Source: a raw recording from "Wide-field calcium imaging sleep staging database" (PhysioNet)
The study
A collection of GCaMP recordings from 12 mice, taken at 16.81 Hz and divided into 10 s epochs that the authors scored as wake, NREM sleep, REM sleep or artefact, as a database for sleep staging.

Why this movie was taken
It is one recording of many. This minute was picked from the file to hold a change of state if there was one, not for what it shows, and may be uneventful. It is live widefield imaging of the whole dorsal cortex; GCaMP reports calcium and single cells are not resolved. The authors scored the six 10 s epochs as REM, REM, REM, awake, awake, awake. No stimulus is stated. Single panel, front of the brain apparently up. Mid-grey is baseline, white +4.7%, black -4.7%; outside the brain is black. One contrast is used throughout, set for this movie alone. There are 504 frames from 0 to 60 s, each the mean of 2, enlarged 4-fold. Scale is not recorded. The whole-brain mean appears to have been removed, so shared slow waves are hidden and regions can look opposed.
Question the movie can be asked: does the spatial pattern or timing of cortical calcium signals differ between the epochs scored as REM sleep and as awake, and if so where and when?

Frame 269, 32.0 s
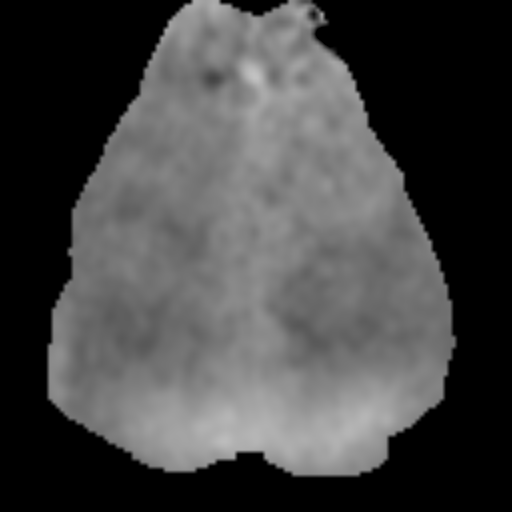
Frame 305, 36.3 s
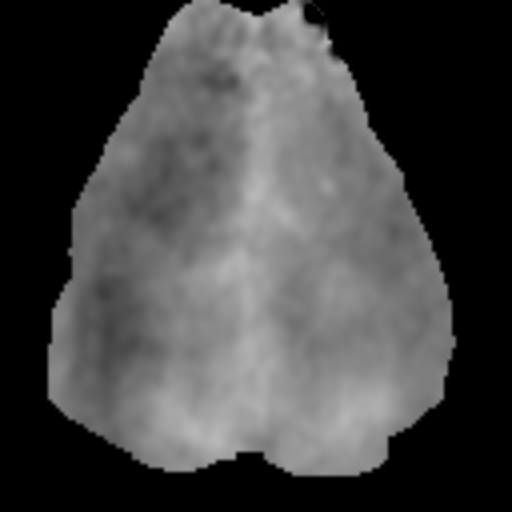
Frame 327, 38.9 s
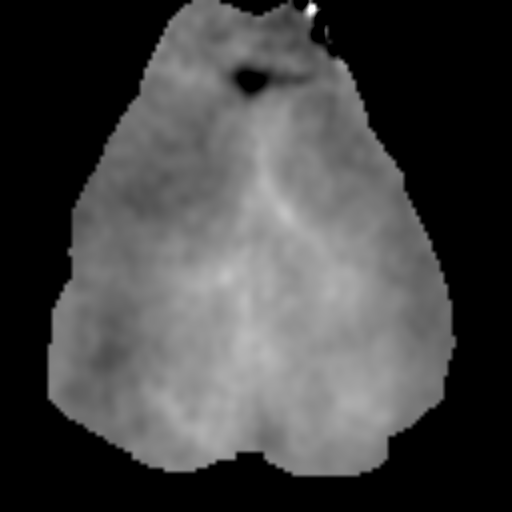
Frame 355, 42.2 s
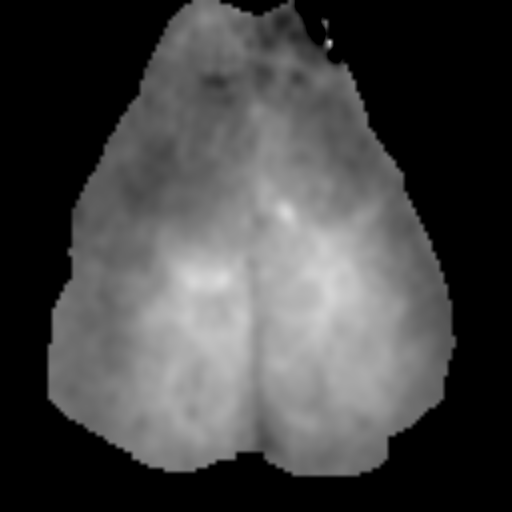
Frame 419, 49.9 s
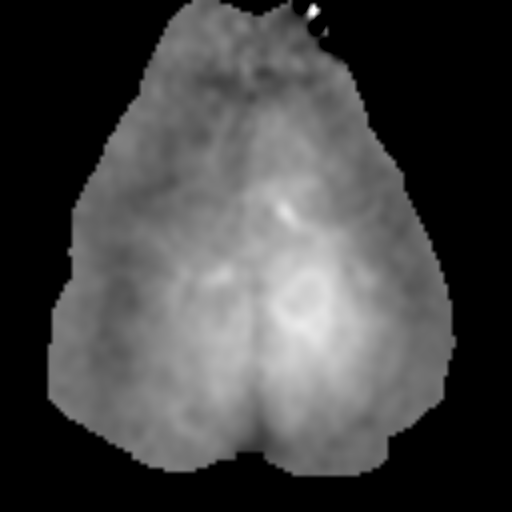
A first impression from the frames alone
Parietal core recovers first; the rim follows and then outshines it. Seen: this territory is a dark disc at 27.3-34.1 s. At 35.9-37.6 s a lighter centre appears inside a darker surround. By 42.7-51.3 s the order is inverted, with a bright ring around a dimmer core in the same place. Inference: two processes with different delays may share the territory, an earlier one in the vessel-poor core (neuronal calcium or capillary blood) and a later one along larger rim vessels. This would offer an internal way to separate neural from vascular change. The core-first step is not described in the notes.

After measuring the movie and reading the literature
Bright parietal ring is probably a vessel loop
As this mouse woke from REM sleep, a pale patch and then a bright ring appeared over one side of its cortex, but they lie in neighbouring places, the ring and its centre brighten together, and the ring's shape matches a vessel-like loop in one other recording of the same mouse.

First, what cannot be tested: there is no raw vessel image or haemoglobin channel, and the dataset's paper was not found, so the vascular cause below is inferred. The case is one transition in one movie, with two repeats in the same mouse.

When this mouse passes from REM to wake, the parietal territory of the right-hand hemisphere goes from about -1.6% to +2.5% relative to the brain mean. The first reader saw a pale centre at 36 s and a bright ring with a dim centre from 42 s, and read them as core first, rim later, in one place. Both features are in the pixels. The link is not.

The pale disc is centred at (85,72), the ring's dim core at (76,74), 9.2 px apart in a brain 97 px wide; 0 of 29 core pixels lie in the disc's inner part. At the disc's site the contrast grows rather than inverts. At the ring's site, core and rim half-rise at 38.10 and 38.21 s and their cross-correlation lag is zero. The same pair returned injected lags of 0.24-1.19 s exactly, and the lag is also zero in fc7 and fc12. These meet the reader's own refuting conditions.

The ring's shape appears in another recording. In fc7, also REM then wake, a REM-minus-wake map shows a branching network with the oblique line and a closed loop at the ring's position. Within 6-9 px the two match at r 0.93-0.89, best at zero shift, with no shifted position as good. The match fades by 20 px; fc12 matches only over 12-20 px, and fc5 not at all. So the loop is seen in 1 of 3 same-mouse movies. I infer surface vessels.

A fixed gain explains the ring well: a zero-lag line on the territory mean gives R2 0.88 in fc6 and 0.92 in fc7, with the same sign although the territory moves oppositely. fc12 is weak and fc5 has the opposite slope. The disc fits gain less well: R2 0.75 in the transition but 0.38 over the minute, so slow redistribution or a small focus remains possible. Its 0.60 s half-rise lead is matched by 4-14% of random positions; a one-frame lead in fc7 and fc12 is too small to weigh.

On waking the territory rises in fc6 but falls in fc7 and weakly in fc12, so its sign does not mark state in these three movies. Undocumented correction or mean regression could produce the ring pattern. The ordinary setting is known: REM raises blood volume and vessels shadow fluorescence (PMC13408869). Nothing here gives an internal way to separate neural from vascular change.

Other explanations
1) First reader's early core and late rim sharing one territory, about 3%: needs co-location and a lag; centres are 9.2 px apart and lag is 0 in 3 of 3 movies tested (fc6, fc7, fc12).
2) A small early focus at (85,72), neuronal or vascular, about 12%: for, an excess of 0.16-0.36% over the linear prediction, half-rise 0.60 s earlier, and a one-frame lead in fc7 and fc12; against, 4-14% of random positions do as well in half-rise, and fc6 lag depends on smoothing (0 or one frame).
3) Slow redistribution, about 30% as a contributor to the disc: brightest point moves from (84,71) at 39-41 s to (82,70) at 44-46 s, and the disc declines after 46 s while ring core and rim keep rising. Real, but not core-to-rim.
4) Processing: whole-brain mean removal, if additive, cancels in a core-minus-rim difference; if by regression it could create pixel gains. Averaging 2 frames limits timing to 0.12 s. One fixed contrast does not affect differences. Haemodynamic correction is undocumented here and could leave vessel-shaped residue; it could by itself produce the ring.
5) Image movement: not fully excluded. REM structure aligns to fc7 at 0,1 px (r -0.52), while a late wide-patch search was uninformative (edge solution, r 0.30); locally the late ring aligns at 0,0, which argues against a 9 px shift.

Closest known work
Nearest: PMC13408869 (passages opened). Widefield imaging of sleeping mice: vessels shadow fluorescence, blood volume rises in REM from posterior cortex and returns promptly on waking. Same: dark posterior-medial cortex in REM that clears on waking in fc6. Differs: no ring or core-rim comparison in the passages read; fc7 and fc12 here change the other way. Left as new: nothing of substance.
PMC7758068 (passages opened): arterioles dilate slowly in REM and blood volume exceeds wake. Same: expected vascular change. Differs: small windows.
PMC12119086 (passages opened): haemodynamic occlusion in GFP mice is comparable to sensor signals and spatially heterogeneous. Same: proposed mechanism. Differs: no sleep states.
PMC9653484 (passages opened): retrosplenial and visual cortex more active in REM after global signal removal. Differs: the parietal territory is dark in REM in fc6.

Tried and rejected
Free ring scans in fc7 landed on other meshes at the search edge, so the ring test was made local. The radius was chosen after a whole-patch match failed (0.11); a check therefore repeats it at five radii and in three movies. Half-rise latency alone misleads: it puts left parietal 0.83 s ahead of right, but cross-correlation gives 0.0 s. Duplicate frames: successive differences are equal for odd and even pairs, so all 504 frames were used.

